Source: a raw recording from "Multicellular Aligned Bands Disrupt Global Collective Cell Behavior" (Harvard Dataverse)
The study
A mechanobiology project in which the authors confine primary pig aortic valve interstitial cells to circular collagen islands, nominally 400 µm across, microcontact-printed on polyacrylamide gels of about 20 kPa, and image them over days. The cell type is inferred from the paper; the files are unlabelled.

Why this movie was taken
It is one of many untreated islands imaged about daily on culture days 1-4, a collection made to follow confined groups of cells over time. The archive's note reads 13-1 as sample 13, dish 1, but 13-1 and 13-2 are two islands cropped from one camera field. Medium is DMEM with 10% FBS, changed every 48 h per the paper. Grey is 10x phase contrast, about 1 µm per pixel (inferred), with no fluorescent marker shown; a caspase dye was added before imaging but is not shown. The four frames are at 0, 27.5, 50.8 and 80.1 h; the first is about 24 h after seeding. Single cells cannot be followed between frames. The island was relocated and cropped each day, so focus, contrast and position vary; black margins lie outside the camera field. Each frame was divided by its smoothed background, then shown at one fixed contrast.

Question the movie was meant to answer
How, if at all, do the cells on a confined island change in number, shape and arrangement over four days of culture?

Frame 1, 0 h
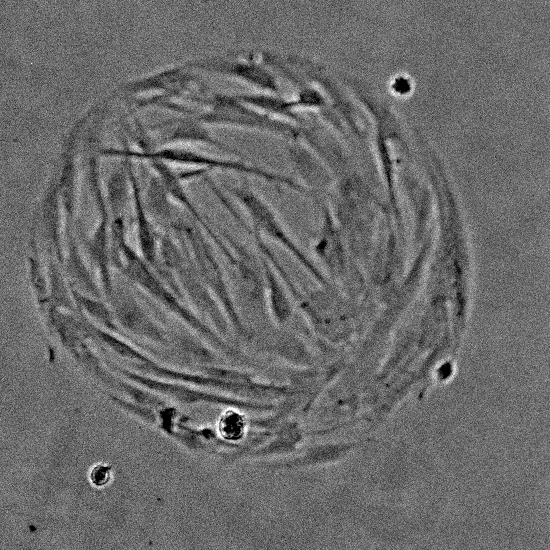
Valve interstitial cells are the fibroblast-like cells that maintain the aortic leaflet's matrix. On stiff substrates or under TGF-β they can become contractile myofibroblasts, with actomyosin stress fibres pulling on integrin adhesions and, through cadherin junctions, on neighbours. Here the collagen disc gives them a place to grip, while the bare polyacrylamide around it offers almost none, so tension must be balanced within the group and across the gel beneath. In another cell type confined on micropatterned gel, traction was highest at the pattern's rim [PMC11285874]. The series asks how number, shape and arrangement change as cells divide, die or detach under this confinement.

About a day after seeding, the cells have already spread across the disc and stop at its edge. Smooth areas between interior spindles could be very flat cells or collagen not yet covered, so a complete sheet is not certain. Rim cells are elongated along the boundary, probably because they cannot extend beyond the collagen, whereas many interior spindles run obliquely across the disc in roughly parallel groups. One thin, high-contrast cell crosses others at an angle, so some overlap is likely. A rounded, refractile cell near the margin could be dividing, dying or loosely attached; phase contrast alone cannot decide. Similar round bodies off the island are probably unattached cells or remnants. Contractility and myofibroblast state are not visible here.

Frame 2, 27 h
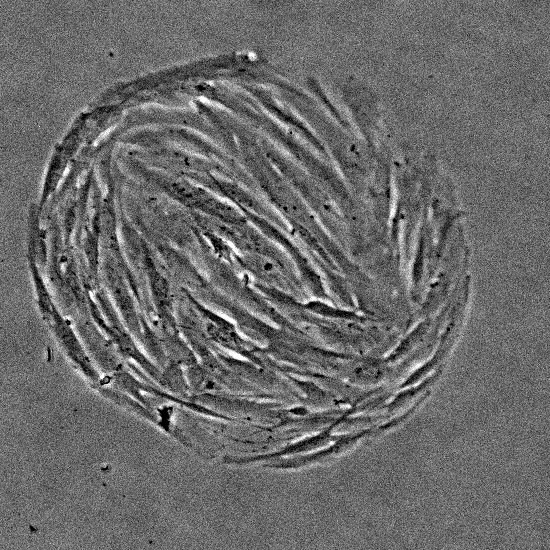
The cells have become a more coherently aligned layer. Spindles now lie side by side across the interior where smooth gaps separated them a day ago, interior alignment has tightened, and the thin cell crossing its neighbours is no longer recognisable. Crowding is likely, with division in serum the obvious source, but no mitosis is visible and the modest rise in cell borders is no more than sharper focus might give. Existing cells lengthening and sliding into register could look the same.

Interior cells keep their oblique axis while rim cells follow the boundary. These orientations meet where cells arch around one end of the central band and converge at the other, each about 70-75% of the way from centre to rim. They resemble the two half-integer defects that other spindle-shaped cells form in small discs [PMC8767198]. Crowding, contact guidance and the collagen edge could produce this without a chemical cue.

The upper-right margin is now ragged and seems indented, suggesting local retraction or detachment, although uneven focus could contribute. The rounded cell near the lower margin has gone: it may have divided, respread or washed away, as the loose bodies outside probably did.

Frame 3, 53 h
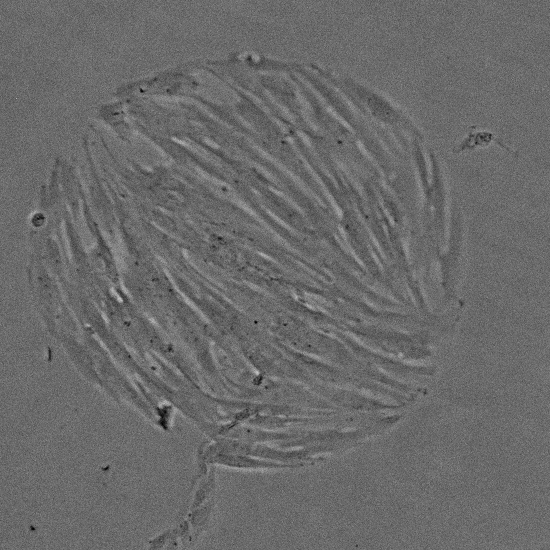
The layer still covers the disc and has settled further into one oblique axis. The central band now reaches nearly from rim to rim, so its spindles meet the boundary almost end-on, and the flattened cells that lined the upper-left margin a day ago are no longer seen there. Rim-parallel alignment has weakened while interior alignment has not, so neighbour alignment is probably outweighing the tendency to follow the edge. Fainter contrast could reflect focus or flatter cells, so it says nothing firm about number.

The upper-right rim is smooth and occupied again: cells refilled the gap, or the earlier indentation was partly a focus effect, so lasting detachment there is not supported.

Some cells are now outside the collagen. A multicellular-looking strand runs from a notch in the lower margin for more than 100 µm across supposedly non-adhesive gel, and a separate body with thin processes lies off the opposite side. In line with the strand, a granular body lies at an angle across the spindles just inside the notch, so its cells may partly overlie the layer. They may be migrating on stray collagen or matrix they deposited; alternatively, rim tension may have peeled them loose. Two other untreated islands also show cells or processes off the collagen at this visit, so a cause shared between islands, such as culture age or handling, is possible. The daily gap hides which.

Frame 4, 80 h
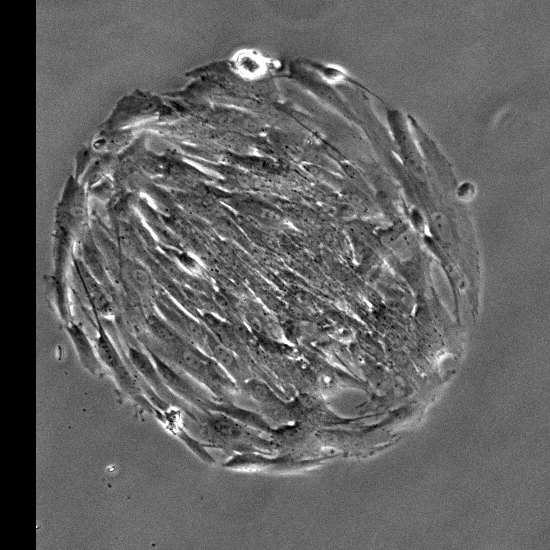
The cells still cover most of the disc with the same oblique interior axis, but the margin has reorganised. Flattened cells again lie along the rim around much of the island, and at the upper-left end the central spindles converge about three-quarters of the way out instead of reaching the boundary. Edge guidance has therefore regained ground at the rim, while neighbour alignment still sets the interior.

The layer is no longer evenly covered. Toward the lower-right end of the central band, smooth, sharply outlined patches, the largest about 45 by 30 µm, interrupt the spindles. They could be small openings pulled between cells under tension or places where a cell is very thin; clearer openings in two other untreated islands at this age favour openings.

The escaping strand is gone and rim cells span its former notch. Its cells may have retracted, detached or been washed off, so the breach was not sustained. In confined aggregates of another cell type, protrusions beyond the adhesive edge also fail to stabilise [PMC11285874]. The off-island body with processes is also absent.

Long, thin processes cross differently oriented neighbours near the left rim, suggesting some overlap. Sharper focus exaggerates this texture and the dark granules, so neither higher number nor true multilayering is established. A large, refractile body at the upper rim could be rounded cells, dividing or dying, or a loosely held clump; local turnover is plausible, but wholesale loss is not evident.

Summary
Valve interstitial cells grip the collagen disc and one another, while bare gel limits spreading, so the group's pattern reflects both neighbour alignment and the edge. At 0 h, about a day after seeding, spindles already spanned the disc, oblique inside and curved along the rim, with smooth areas between them. By 27 h spindles lay side by side, with two convergence zones about 70-75% of the way out where interior and rim orientations met; the upper-right margin looked ragged. By 53 h the oblique band reached nearly rim to rim, rim-parallel alignment had weakened, the ragged margin was occupied, and a strand extended onto nominally non-adhesive gel. By 80 h the strand was gone and flattened cells again lay along much of the rim around a still-oblique interior, but a few smooth, outlined patches near one end of the band suggest small openings or very thin cells. The island's overall diameter stayed within about 3%, so there was no wholesale inward retraction or lasting outward spread; that does not rule out tension or local detachment. Division may have added cells and contractility probably helped align them, but neither was observed directly.

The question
Partly answered. Arrangement is clearest: interior alignment rises from 0.70 at 0 h to 0.87 at 27 h and 0.91 at 53 and 80 h (1 is perfectly parallel), always on an oblique axis, while alignment to the rim is strong at 0 and 27 h, weak at 53 h and strong again at 80 h. Shape is less certain: interior spindles look more closely packed after 0 h, but focus and contrast differ at every visit. Number is not answered. Cell borders across the interior rise only modestly from 0 to 27 h, within what sharper focus might give, and show no consistent increase after that; nuclei cannot be counted reliably, and division, death and detachment were not seen directly. Other untreated islands share some features, including off-island cells at 53 h and openings at 80 h, but a few islands cannot establish the typical course.

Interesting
1. The interior axis at 80 h lies within about 15° of that at 0 h. Early alignment may template later order, perhaps through oriented matrix. Persistence is fairly certain; memory is a guess, and another untreated island that was sparse and less ordered inside at 0 h also formed one axis by 27 h, so an early template may not be needed. Continuous imaging with fibronectin and collagen staining, or reseeding on decellularised islands, would test it.

2. A strand crossed the boundary at 53 h but was absent at 80 h, and two other untreated islands had off-collagen cells or processes at 53 h but not at 80 h. Local matrix or stray collagen may have allowed a temporary escape, rim tension may have peeled cells off, or a shared handling step such as a medium change may have contributed. The strand is clear, its cause uncertain. Hourly imaging, traction maps, labelled collagen and a log of medium changes would separate these.

3. A small refractile body sits at nearly the same upper-rim site at 0, 27 and 53 h; at 80 h a much larger rounded body lies there beside a similar small one. Repeated rounding or shedding at a high-stress site is possible, but lodged debris with a separate late event is equally plausible, especially as an unchanging dark body marks the lower-left rim throughout; confidence is low. The recorded caspase channel, a nuclear dye and more frequent imaging would help decide.

